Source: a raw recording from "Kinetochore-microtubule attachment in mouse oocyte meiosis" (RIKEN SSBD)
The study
The authors ask how the stability of kinetochore-microtubule attachments is regulated in space and time during meiosis I in mouse oocytes, including how Aurora B/C kinase at kinetochores relates to stretching of the bivalents (paired homologous chromosomes).

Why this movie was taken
It is one of several similar recordings of oocytes expressing an outer and an inner kinetochore marker, and was not chosen for what it shows. The folder name says the first 5 h of meiosis I; the stage at the first frame is not recorded. No drug or other treatment is stated. Left panel: confocal fluorescence, maximum projection of 17 planes 1.5 µm apart; green is Hec1-mEGFP (outer kinetochore), magenta is tdTomato-CENP-C (inner kinetochore). Right panel: transmitted light, middle plane only. There are 16 frames about 19.5 min apart, from 0 to 292.2 min; 0.060 µm per pixel, field 27 µm. Depth is lost in the projection, and fast movements fall between frames. Images are smoothed, gamma 0.8, with fixed contrast per channel, so a weak channel can show mostly background; bleaching is uncorrected. Jumps of the whole field are probably microscope re-centring.

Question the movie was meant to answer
How do the positions and signals of the inner and outer kinetochore markers change, if at all, over about 5 h?

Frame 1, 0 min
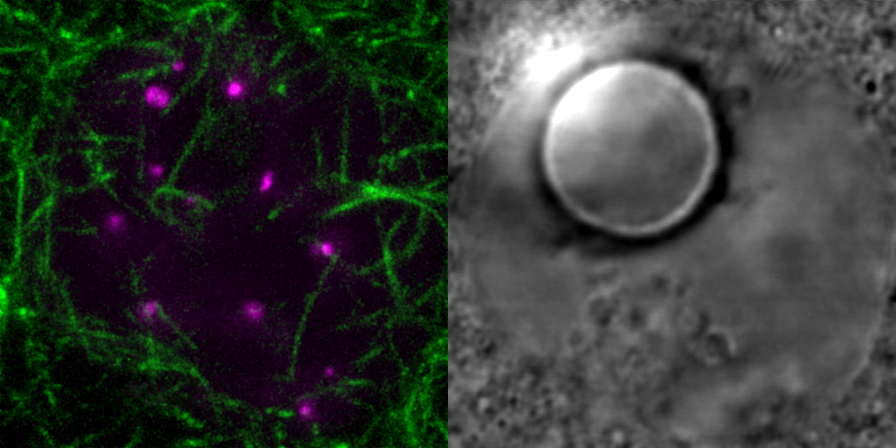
The cell is a mouse oocyte that still appears to be in prophase I arrest, with its nucleus (the germinal vesicle) intact. A smooth nuclear area more than 20 µm wide excludes the granular cytoplasm and holds a round nucleolus about 10 µm across. When meiosis resumes, the envelope breaks down, microtubules build a spindle without centrioles, and 20 bivalents must be captured, stretched and aligned by their kinetochores. CENP-C anchors each kinetochore to centromeric chromatin; Hec1, within the Ndc80 complex, grips microtubules from the outer face. Aurora B/C can loosen that grip by phosphorylating Hec1, and the study asks how attachments become stable as bivalents stretch.

For now the two layers are apart. CENP-C already marks centromeres as about a dozen spots inside the nucleus, several near the nucleolus. Twenty bivalents carry 40 fused sister-kinetochore pairs, so many centromeres are probably clustered, overlapping in projection or too dim to see. Hec1 shows no clear spots on them and instead lines curved cytoplasmic filaments, probably microtubules that the expressed protein binds outside the nucleus. The few filaments crossing the nuclear area probably lie above or below it. The intact envelope probably keeps most Hec1 from centromeres, though outer kinetochore assembly may also await cell-cycle kinase activity.

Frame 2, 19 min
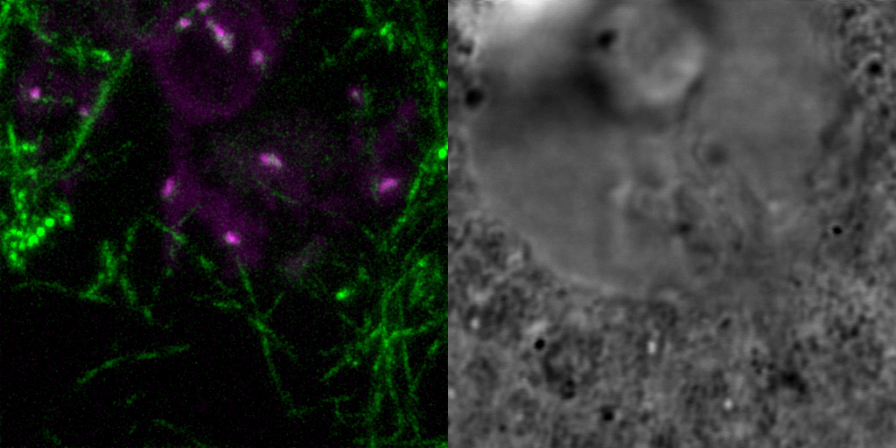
The oocyte is now leaving prophase arrest: its nuclear envelope has probably become permeable to proteins, and its kinetochores are gaining their outer layer. The diffuse CENP-C that filled the nucleus, about 25 µm wide at 0 min, has nearly gone while the centromere spots stay bright, so bleaching cannot explain it; the free pool has probably leaked out, with some binding chromatin. Weak diffuse Hec1 has appeared in the same area, and Hec1 overlaps most visible CENP-C spots, including the cluster on the nucleolus, where none was clear before. Rising CDK1 activity probably favours this outer assembly.

The nucleolus is probably dissolving: it has shrunk from about 10 to 6–7 µm and lost its sharp rim. Part of its blurring may be focus, but a ring of faint CENP-C signal about 7 µm wide in the projection supports real shrinkage. That ring and nearby patches probably mark condensing chromatin.

Granules are still kept out of the nuclear area. In other cells and oocytes, too, the envelope first leaks proteins while still holding back large structures, and ruptures later (PMC7028370). Hec1-lined filaments remain mostly around it, with no spindle yet. A beaded Hec1 cluster beside the nucleus could be a microtubule-organizing centre or an aggregate.

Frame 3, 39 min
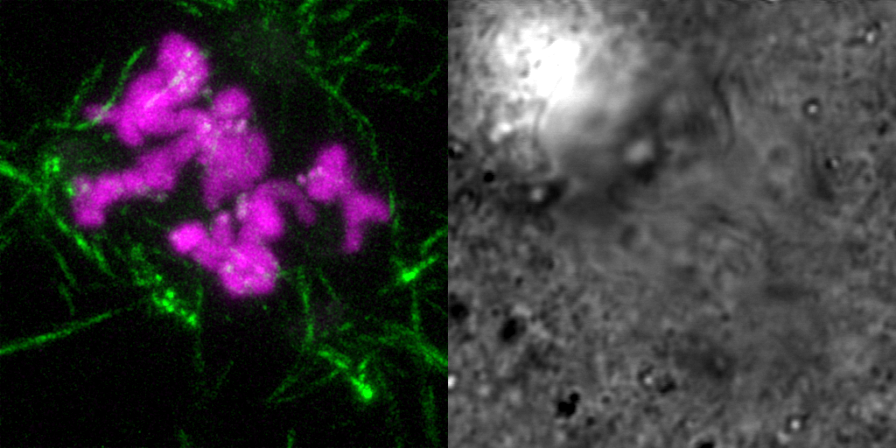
The oocyte has probably undergone germinal vesicle breakdown: the large nucleolus is no longer recognisable, and fold-like streaks, perhaps collapsing envelope, cross the once-smooth nuclear area. Some granules lie there too, but most of it still looks finer than the cytoplasm, so mixing seems incomplete. The chromatin has condensed into thick, lobed masses, several bivalents probably overlapping in each, spread across about 19 µm with no metaphase plate.

The CENP-C channel now outlines whole chromosomes, far brighter than the faint chromatin at 19 min. Condensation alone seems unlikely to explain such a rise; free CENP-C, mixing across the opened envelope, probably binds along chromatin, though a second chromatin label in this channel cannot be excluded. Either way, this glow masks centromeric CENP-C, so its brightness does not measure inner kinetochore assembly.

Hec1 marks small, often clustered spots on the chromosomes, consistent with kinetochores keeping their outer layer. Hec1-lined filaments surround the chromosomes, and some reach or overlap them in projection, but they form no bipolar spindle, so stable end-on attachment cannot be inferred.

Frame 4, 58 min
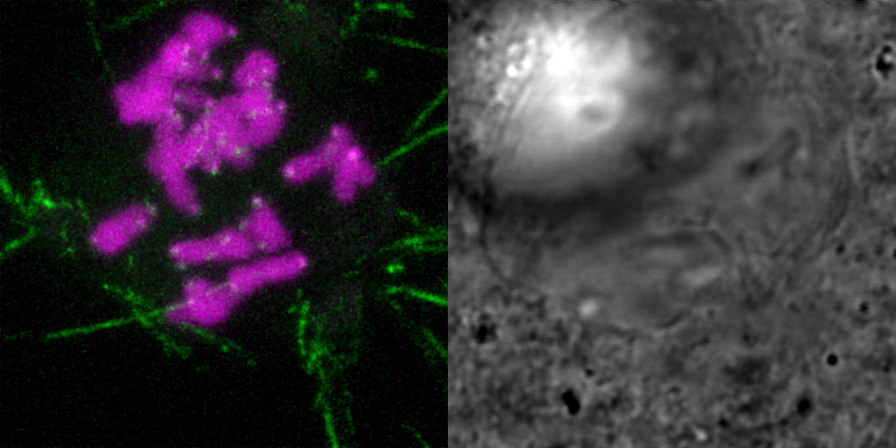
The condensing chromatin is resolving into separate chromosomes. Several smooth rods about 4–5 µm long and 2 µm wide, probably single bivalents, have come free of the lobed masses, while the rest still overlap in a clump. Condensin-driven compaction probably shortens and stiffens the arms.

Small CENP-C spots now stand out at many rod tips, often with Hec1, so inner and outer layers sit together there. Mouse centromeres lie almost at chromosome ends, so this position alone does not show that spindle pulling has stretched the bivalents. Hec1-lined filaments remain mostly around the chromosomes, touching only a few in projection; there is no spindle axis or alignment.

The chromosomes lie within a smooth, granule-poor area over 20 µm wide with curved edges, perhaps bounded by envelope remnants or simply slow to be invaded by organelles. A faint Hec1 haze fills the region around the chromosomes and is brighter than the filament-free cytoplasm. It could sit on fine microtubules of an early spindle mass, or be soluble protein in a space with few organelles.

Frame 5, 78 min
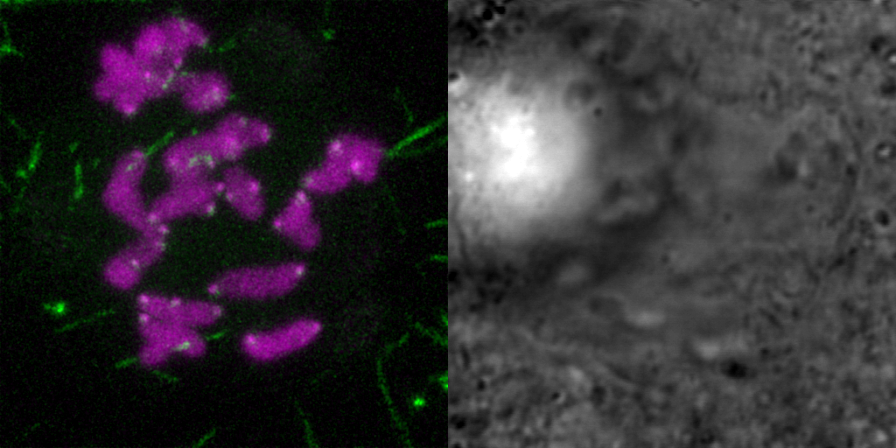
The bivalents are separating further: the large clump has broken into smaller groups and single rods around chromosome-poor gaps, spread across about 21 µm. Continued compaction and loss of contacts between neighbours probably drive this, with early microtubule pushing possible; the projection may make some gaps look wider or narrower.

At least two isolated rods, 5–6 µm long, carry CENP-C spots near both ends. That is the arrangement expected of a bivalent with one fused sister-kinetochore pair per homologue, but the rods point in different directions, so they show no shared spindle pulling. Hec1 accompanies many of the spots.

The Hec1-lined filaments outside the chromosomes are shorter and sparser, while a few short ones now lie between or across chromosomes. The oocyte is probably dismantling its long-lived array and starting microtubule growth nearer chromatin, although bleaching or redistribution of Hec1 could also dim the filaments. No bipolar axis is visible. The curved borders of the smooth area are also less distinct, consistent with gradual mixing or a focus change.

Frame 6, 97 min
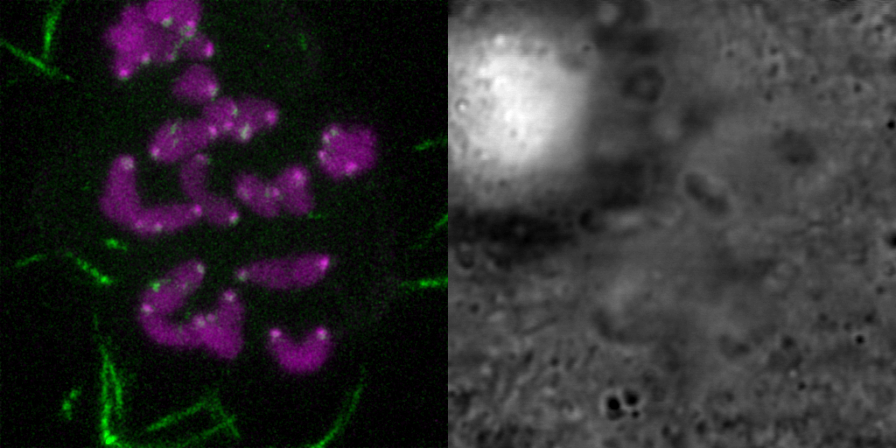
The bivalents are still unaligned, but they are turning and bending as they separate. A rod that lay nearly straight at 78 min is now a U with both CENP-C spots at its tips facing the same way, while a neighbouring rod, about 5 µm long, keeps its spots at opposite ends and has not lengthened. Transient microtubule contacts could bend the first, but no filament visibly reaches its tips, so rotation in projection or flexible arms are equally possible. The chromosomes now span at least 22 µm, with the uppermost group partly out of view.

CENP-C spots stand out more sharply because the arms have dimmed by about a fifth since 78 min while the spots keep their height above the arms. Bleaching should dim both, so arm-bound CENP-C is probably coming off while the centromeric pool stays. Hec1 remains on many spots, so the two layers persist without evident tension.

Prominent Hec1-lined bundles now lie outside the chromosomes, some converging on a bright focus, perhaps an organizing centre. Few filaments remain between chromosomes, so my 78-min suggestion that the outer array was dismantling in favour of growth near chromatin is not supported.

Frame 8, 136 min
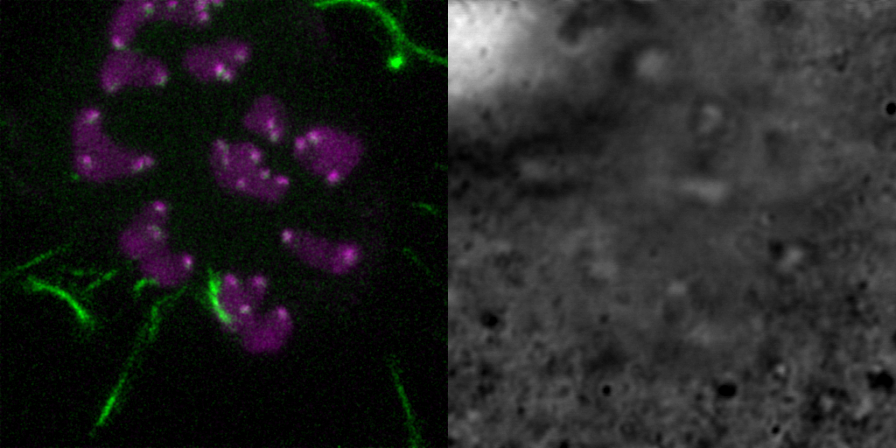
The bivalents remain in a pre-alignment state, but microtubules now seem to be reaching the edge of the chromosome group. At 97 min the Hec1-lined bundles near there lay mostly outside. By 136 min a bright bundle about 3 µm long lies against the lowest chromosomes, close to several CENP-C spots, and a long filament ends near the neighbouring pair. These may be early, probably lateral contacts, although projection can bring separate structures together.

The bivalents also regroup locally. The isolated U has rotated or folded and now abuts other chromosomes, while a wide gap without prominent filaments has opened between the left and central groups. Drift or microtubule pushing could do either.

No stretching accompanies this: the isolated rod's two CENP-C spots went from about 5 to 4 µm apart, through compaction or tilt. Hec1 still accompanies many CENP-C spots, and CENP-C on the arms has dimmed further, making the centromeres clearer. No bipolar axis is visible, so stable, tension-bearing attachment remains unlikely.

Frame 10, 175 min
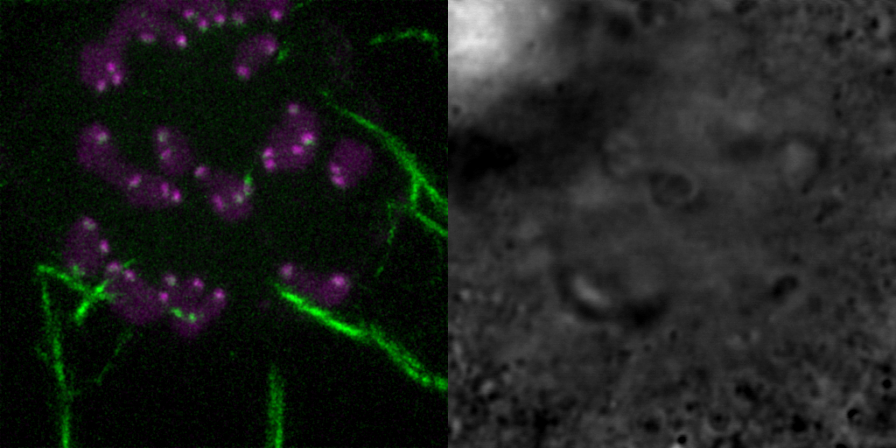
The bivalents now sit in arcs around chromosome-poor gaps, and many CENP-C spots lie on the gap-facing side with the arms outward. In mouse prometaphase, chromosomes move along the surface of an apolar, spherical microtubule mass before it becomes bipolar (PMC12457643), so an early spindle may occupy the gaps. The faint Hec1 haze, about three times the outer level across a region about 20 µm wide, fits such a mass, but the CENP-C channel is also raised there, so soluble protein or stray light may contribute.

Labelled bundles have lengthened or moved inward. One over 10 µm long now runs beside the isolated rod, and crossing bundles overlap the lower group, fitting lateral contact if they share its depth. The rod still shows no stretching: its CENP-C spots are just over 3 µm apart, from almost 4, through compaction or tilt.

On the right, a cluster whose spots faced inward at 156 min has separated into two. The rounder body carries two neighbouring CENP-C spots on one side, not the opposed arrangement expected under bipolar tension, unless it is seen obliquely. Hec1 persists on many kinetochores, without alignment.

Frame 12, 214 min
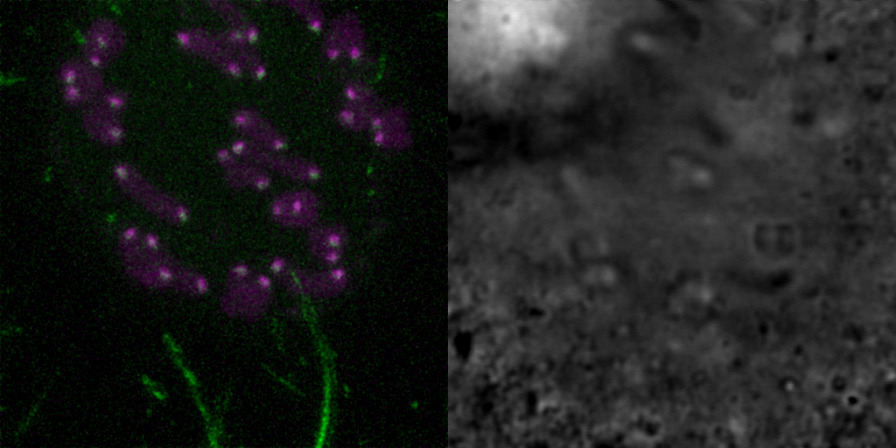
The bivalents have opened into a looser oval about 21 µm wide, with a few still inside it, so chromosomes are spreading around a shared space rather than aligning in a plate. The Hec1 haze inside the oval is about four times the outer level and fills a smooth, rounded region. It could sit on fine spindle microtubules, or be soluble in granule-poor cytoplasm, so the proposed spindle there remains a guess.

The Hec1-lined bundles at the right and over the lower-left group have gone from view, and the one beside the isolated rod has thinned and changed angle. The close contacts I noted at 175 min were therefore mostly transient, and the bundles have probably disassembled, moved or lost Hec1.

That rod's CENP-C spots went from about 3 to 4 µm apart, then 3.8 µm, which tilt could explain. Another rod on the left holds spots at opposite tips but went from about 4.8 to 4.5 µm. About 10 of 14 pairs that can be told apart lie within 30° of one direction, perhaps an early shared axis, but the rest do not. Hec1 stays with most CENP-C spots, without clear sustained stretching.

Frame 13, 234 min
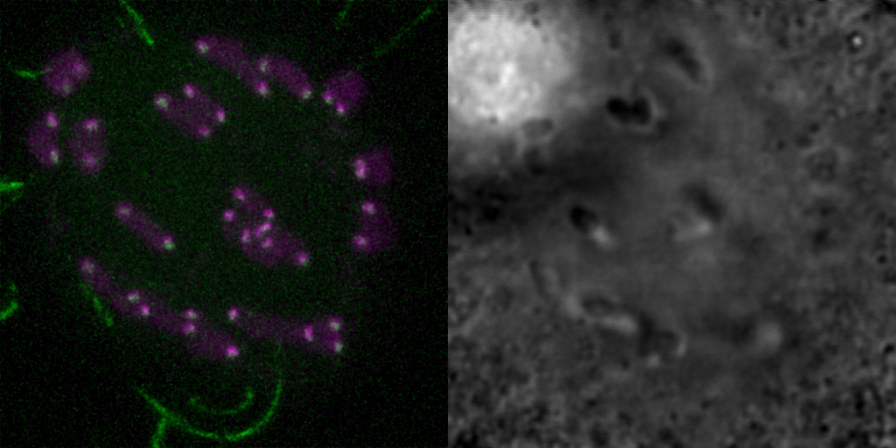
The bivalents have settled into a clearer ring, about 20 µm across, around a shared interior with a few inside it, while more of them point the same way; they still form no plate. On the right, several carry paired CENP-C spots on the inner face with their arms pointing outward, while those along the lower edge lie end to end along the curve. A microtubule mass inside could arrange them this way, as in mouse prometaphase. However, the ring roughly follows the border of the smooth, granule-poor area, so chromosomes confined at its edge, perhaps by envelope remnants, are equally possible. The Hec1 haze still fills that area without visible filaments.

About 13 of 17 pairs now lie within 30° of one direction, so the slant I noted at 214 min has held and slightly strengthened. That is easier to explain by microtubules sorting toward two poles than by confinement alone, though those following the lower edge contribute to it.

Labelled bundles stay mostly outside. The long one that reached the lower chromosomes is gone, and curved bundles now bend below them, again arguing against lasting attachment there. The left rod has moved inside the ring, its CENP-C spots going from about 4.5 to 3.4 µm apart through tilt, compaction or relaxation. Hec1 stays with most CENP-C spots, so kinetochores keep both layers without sustained stretching.

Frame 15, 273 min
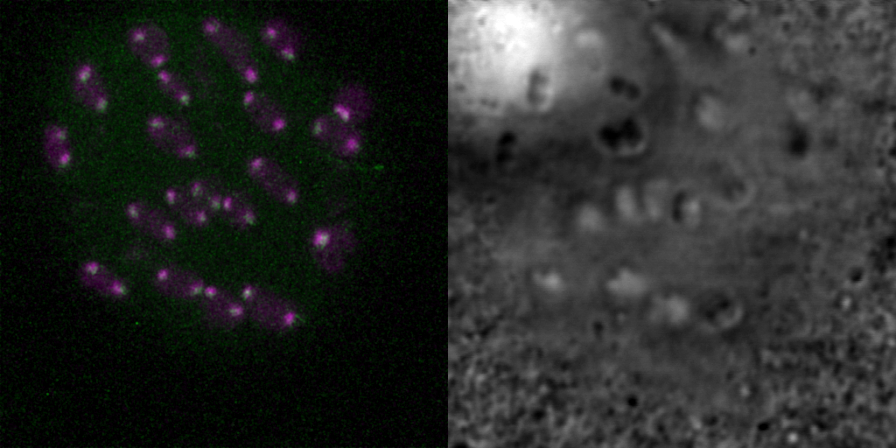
The bivalents have completed a gradual turn onto a shared axis, the strongest sign so far that microtubules are pulling or guiding them as one system. The ring broke up by 253 min, and at 273 min about 20 bodies fill a disc; 16 of 17 clear pairs lie within 30° of one direction, with CENP-C and Hec1 together at opposite ends, so many sister-kinetochore pairs probably face opposite poles. A few at the right remain off-axis or are seen end-on. In other mouse oocytes a stable bipolar spindle forms about 3.4 h after envelope breakdown (PMC7253481), which fits this timing.

They show no stretching: the middle CENP-C spacing is about 2.1 µm, down from 3.0 at 234 and 2.5 at 253 min. Tilt of the axis toward the viewer, compaction or weak, unstable attachments could all do this. No edge-on plate is visible, but more bivalents now show in the single transmitted-light plane, so they may be gathering at one depth.

The Hec1-lined bundles largely vanished by 253 min, perhaps through disassembly, movement or a focal shift. Meanwhile the haze has risen to about five times the outer level, from under four at 234 min. Some Hec1 may have moved onto spindle microtubules, but the round haze shows no poles, so the spindle remains inferred.

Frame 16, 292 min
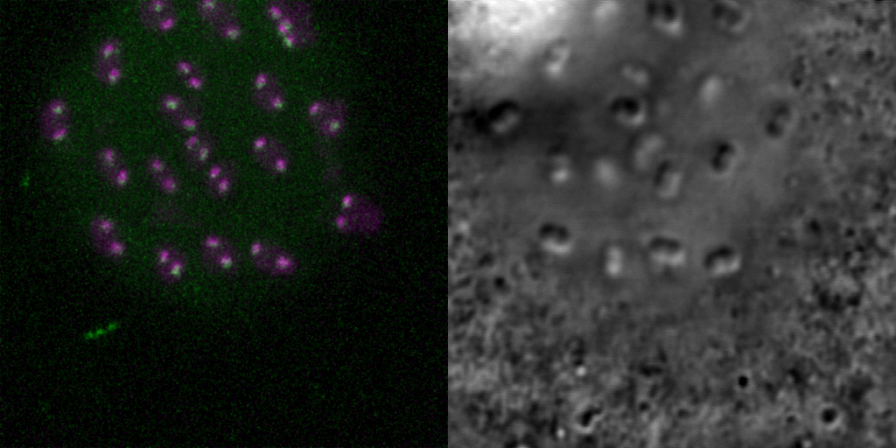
The bivalents are still co-oriented, and they now look like a forming plate or belt seen nearly along the spindle axis. Nearly all of the roughly 20 spread evenly over a disc about 19 µm wide, and all but one or two are distinct in the single transmitted-light plane, so their centres probably share one depth. Almost every pair keeps CENP-C and Hec1 at opposite ends and slants broadly alike, yet the middle spacing has dropped again, from about 2.1 to 1.5 µm, and the axis has turned steeper. A spindle tilting toward the viewing axis would explain the shortening and the disc together; synchronous compaction or loss of weak tension is less economical but possible. True bivalent length is hidden, so stretching can be neither shown nor excluded.

The Hec1 haze is now a nearly circular area about 17 µm across, still about five times the outer level, which fits a spindle seen end-on, though its microtubules remain inferred. The right-hand bivalent shows two spots on its inner face with its arms outward, so it has not joined the plate or belt.

A short Hec1-lined bundle outside contacts no chromosomes. Over the movie, the oocyte has built two-layered kinetochores and oriented most bivalents, but stable, tension-bearing attachment is not demonstrated.

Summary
In mouse meiosis I, CENP-C anchors kinetochores to centromeric chromatin and Hec1 links them to microtubules. At 0 min the nucleus was intact, with CENP-C on centromeres and free in the nucleus, and Hec1 on cytoplasmic filaments. By 19 min the free nuclear CENP-C had nearly gone and Hec1 had joined the centromeres, so the envelope was probably leaking proteins, while granules were still excluded; by 39 min chromatin had condensed and CENP-C covered whole chromosomes. Bivalents separated into rods (58–97 min), and labelled filaments touched some only transiently (136–214 min). They formed arcs (175 min), a loose oval (214 min) and a ring (234 min), while pointing increasingly alike: about 10 of 14 pairs within 30° of one axis at 214 min, 13 of 17 at 234 and 16 of 17 at 273. This suggests a bipolar spindle that is not itself resolved.

At 292 min the bivalents fill a disc about 19 µm wide, nearly all are distinct in the single transmitted-light plane, and their paired spots are close. Together these favour a forming plate or belt seen nearly along the spindle axis; a loose prometaphase array remains possible.

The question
The movie answers partly. CENP-C is centromeric throughout, though masked by arm signal at 39 min; its spots keep about the same height above the arms from 78 to 292 min. Hec1 is absent from them at 0 min, overlaps them by 19 min and then stays at a roughly steady level. Spot positions change clearly: scattered in the nucleus (0 min), at rod tips (58–97 min), around arcs and a ring (175–234 min), then in co-oriented pairs filling a disc (273–292 min). Projected spot separation falls from up to 5–6 µm at 78 min to a middle value of 3.0 µm at 234, 2.1 at 273 and 1.5 at 292 min. Tilt and compaction cannot be separated in projection, so stretching is neither shown nor excluded. Hec1 and CENP-C pair spacings differ by no more than about one pixel (0.06 µm), so a change in inner–outer distance cannot be judged; nor can attachment stability or Aurora B/C activity.

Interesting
First, free CENP-C left the nucleus and Hec1 reached centromeres between 0 and 19 min while granules were still excluded. The timing is fairly certain; a leaky envelope is the simplest cause, as envelopes elsewhere leak proteins before they rupture (PMC7028370), but Hec1 import and CENP-C binding to chromatin could contribute. Dextran tracers, frequent imaging and CDK1 inhibition could test this.

Second, CENP-C coated chromosome arms, then faded there about fourfold from 39 to 292 min, while the centromere spots held steady from 78 min. Bleaching should dim both, so arm-bound CENP-C probably leaves while the centromeric pool is stable or replenished; another chromatin label in the channel cannot be excluded. Sibling oocytes show the same coating. Lower expression, endogenous tagging, a separate DNA label and FRAP would help.

Third, Hec1-lined filaments were dense at 0 min and nearly gone from 253 min, while a Hec1 haze around the chromosomes, present by 58 min, rose from about three times the outer level at 97 min to five times at 273–292 min. In a sibling at 5–6 h the haze is spindle-shaped, so Hec1 may move from cytoplasmic microtubules to the spindle. Phosphorylation could also lower its affinity, and exclusion of organelles could concentrate soluble protein, since the CENP-C channel is raised there too. The filaments may reflect overexpression, especially if "Nuf" means that its partner Nuf2 was co-expressed, which is a guess. Tubulin imaging, nocodazole and phospho-mutant Hec1 could distinguish these.

